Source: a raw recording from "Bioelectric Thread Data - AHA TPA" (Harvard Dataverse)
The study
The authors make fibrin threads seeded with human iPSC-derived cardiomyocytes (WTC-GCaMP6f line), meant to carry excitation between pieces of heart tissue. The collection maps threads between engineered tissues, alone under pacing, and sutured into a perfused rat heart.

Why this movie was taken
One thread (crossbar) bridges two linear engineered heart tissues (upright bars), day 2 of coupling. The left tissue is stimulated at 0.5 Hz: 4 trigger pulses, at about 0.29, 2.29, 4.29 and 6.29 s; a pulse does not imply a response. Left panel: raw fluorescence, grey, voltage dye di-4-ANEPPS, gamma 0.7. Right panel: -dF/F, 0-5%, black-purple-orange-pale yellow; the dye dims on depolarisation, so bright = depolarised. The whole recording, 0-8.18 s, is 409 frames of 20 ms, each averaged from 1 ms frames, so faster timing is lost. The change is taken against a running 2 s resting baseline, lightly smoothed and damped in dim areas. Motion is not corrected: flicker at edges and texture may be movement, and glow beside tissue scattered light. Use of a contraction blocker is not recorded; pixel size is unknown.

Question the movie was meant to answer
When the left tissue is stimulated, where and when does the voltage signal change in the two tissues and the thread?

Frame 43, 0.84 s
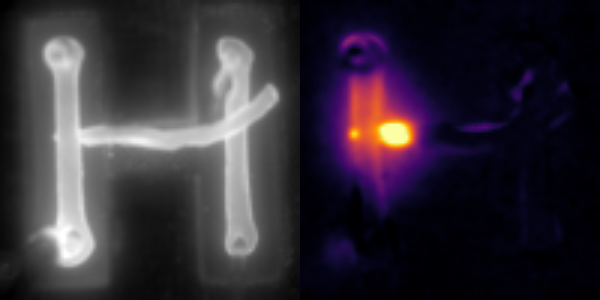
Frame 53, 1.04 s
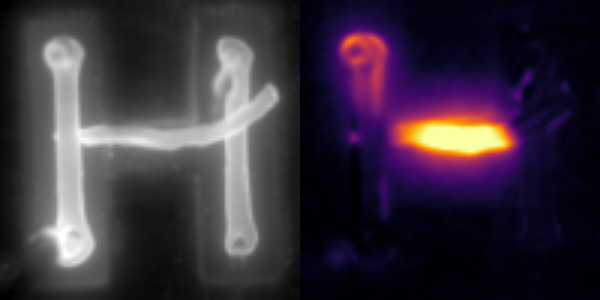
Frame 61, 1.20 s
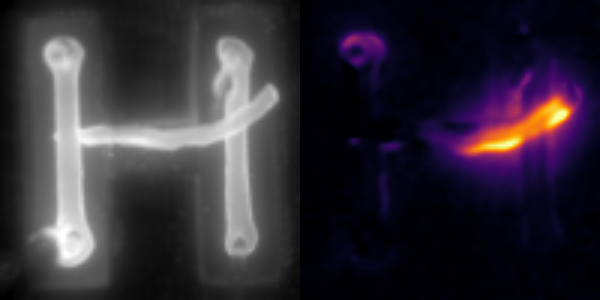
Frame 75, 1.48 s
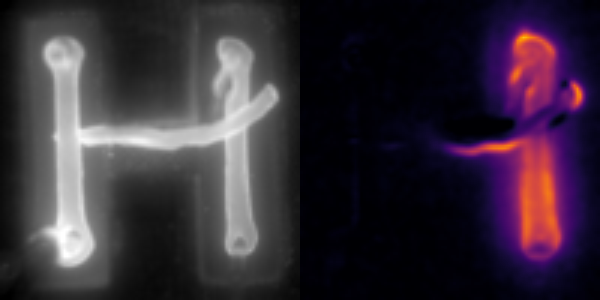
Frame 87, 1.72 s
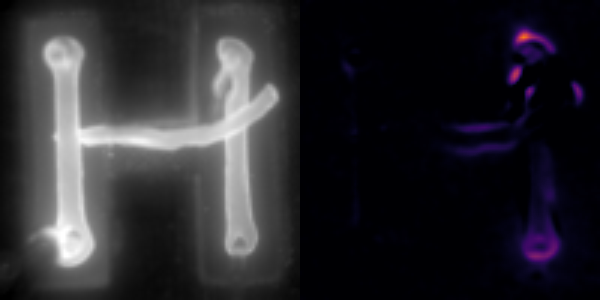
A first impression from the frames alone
Transfer from tissue to thread looks slower than transfer from thread to tissue, opposite to the simple source-sink expectation. Seen: the left muscle wave passes the thread level at about 0.70 s (beat 1) and by 2.75 s (beat 2). The thread's near end begins to fire only at about 2.79 s and is full width by 2.83 s, so the lag is about 0.1 s; later beats are similar. At the right crossing, tracing the muscle spread back leaves only about 0.03-0.06 s. Established: a large source driving a thin strand should capture easily, and a thin strand driving a larger muscle should be the harder step. Inference: the left contact may have fewer junctions or a hidden path length, or only part of the overlap may be coupled. The notes treat the right junction as the difficult one and never compare the two delays.

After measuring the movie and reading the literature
Heart tissue drives its thread slowly, sometimes fails
In one lab-grown preparation joined by a living thread, the signal pauses about a tenth of a second at each junction; which junction is slower varies between recordings, and at 1.5 Hz one tissue-to-thread contact slowed beat by beat and failed on 2 of 11 beats.

First, what could not be tested: the 1 ms data, motion correction, contact staining and left-tissue pacing at 1.5 Hz were unavailable, so neither cause nor a general direction rule is established. One measurement went against the rule: in the unpaced trial all 4 forward beats show a longer delay at the right contact (112-122 ms) than at the left (74-77 ms).

Excitation climbs the left tissue, enters the thread, crosses and activates the right tissue. The first reader saw about 0.1 s lost on entry and 0.03-0.06 s on exit, and suspected a poor left contact.

The left lag is real. Overlapping pixels carry two upstrokes about 100 ms apart. Muscle arrival to first thread firing takes 87-89 ms in 4 of 4 beats, and 81-88 ms in 8 of 8 repeat beats. The thread starts at the tissue margin and spreads both ways, so a long hidden path is unlikely.

The contrast is overstated. The traced-back right delay is 64-71 ms in those 12 beats, and the first directly resolved muscle is 82-105 ms late. The gap is about one 20 ms frame; frame averaging and a concealed origin could produce it.

With the other tissue leading, the crossing contact needs 128-135 ms from tissue to thread at 1 Hz (3 beats) and about 160 ms in one spontaneous beat. The opposite contact takes roughly 85-133 ms from thread to tissue, depending on the pixel. So the left contact is not the poor one, but a worse crossing contact explains this as well as direction does.

At 1.5 Hz, entry at the crossing grows 229 to 267 ms and fails, restarts at 164 ms, grows to 312 ms and fails again: 2 of 11 beats dropped, with muscle passing on schedule in both. Frame averaging cannot make such changes. All 9 thread waves reached the far tissue, yet that exit also lengthened, 143 to 207 ms.

The source-sink premise does not fit: the thread is nearly as wide as the tissue (7 against 8-9 px), with a larger, faster optical signal. Sparse day-2 contacts with a weak source would explain this; that is inference.

Nearest known is the AV-node step delay with Wenckebach periods (PMC10154624); Wenckebach-like coupling is mentioned for implanted engineered tissue (PMC12477673), and expansion asymmetry is textbook (PMC4201087). The record reports none of it here. What remains new is the same behaviour in one engineered thread bridge.

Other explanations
1. Left contact specifically poor (first reader). For: lag in 12 of 12 paced beats. Against: B is slower than A for the same tissue-to-thread step (128-165 against about 75-118 ms), though at different rates and trials. As sole cause: about 10%.
2. Estimator artefact: left measured directly, right back-extrapolated. For: gap only about 20 ms, first resolved right muscle 82-105 ms late, 033 reverses it. Against: large entry delays and block at B need no back-extrapolation. As cause of most of the stated contrast in this movie: about 60%.
3. Contact B simply worse than A, whatever the direction. For: B exceeds A in 033 forward (4 of 4), 033 reverse (1 of 1) and 053 (3 beats). Against: at 0.5 Hz B is 64-71 and A 81-89 ms. About 45%, as likely as or likelier than a direction rule.
4. Hidden path in the overlap. For: thread partly concealed at A. Against: thread starts at the margin and spreads both ways; at B the delay changes with rate while muscle timing is nearly constant. Partial contribution: about 20%.
5. Motion or scattered light. For: motion uncorrected, thread edges flicker, upstrokes mix. Against: two upstrokes repeat over 12 paced beats; the thread wave disappears in dropped beats while the muscle wave does not. As cause of the lags: about 5%.
6. Thread refractoriness in 056. For: delay shortens after each dropped beat. Against: thread signal is at baseline before the next input. About 25%; both may act.

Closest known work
Nearest: PMC10154624 (passages opened): rabbit AV node and Purkinje-ventricular junctions, di-4-ANEPPS, double upstrokes in single pixels, atrium-to-AVN step delay growing 26 to 89 ms before a dropped beat. Same pattern and dye; native tissue, not an engineered thread.
PMC12477673 (passages opened): mini-EHTs implanted in rabbit heart, coupling delay 89 +/- 50 ms, ratios 2:1 to 4:1, Wenckebach-like lengthening in at least one preparation without statistical support. Same kind of hiPSC graft; calcium signal, acute, attributed to non-gap-junction coupling.
PMC4201087 (passages opened): strand-bulk expansions; thin strand into bulk is delayed or blocked, the opposite direction is safe, partial uncoupling can restore bidirectional conduction. Differs because thread and tissue here are similarly wide.
PMC12787915 (passages opened): new contacts between monolayer and fibre-borne rat cardiomyocytes, significant transfer delay, every second wave transmitted at about 3 h. Single cells, one direction.
PMC6864514 (abstract only): source-sink mismatch in engineered pacemaker nodes; no thread bridge.
Left as new: Wenckebach-type entry failure (2 of 11 beats) and step delays at both contacts of an engineered thread bridge, in one preparation.

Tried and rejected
A check is void: the main movie's values overflowed (uint8); redone in a check. Half-maximum maps blend muscle and thread in overlap pixels; replaced by upstroke peaks. Two-sigmoid fits are unidentifiable at B for thread-to-tissue. Averaged 053 beats were misaligned; single beats used. The 053 table in a check picked thread peaks as muscle in some beats and was not used; nor was the row-61 value of pulse 10 in 056 (37 ms, a thread peak). The a check list for 056 mixed beats and was replaced by a check. My earlier statement that the A exit barely changes in 056 (97 to 118 ms) used (50,79), where the thread tip shows and may be the source; rows 42-46 lengthen more, so it is withdrawn.

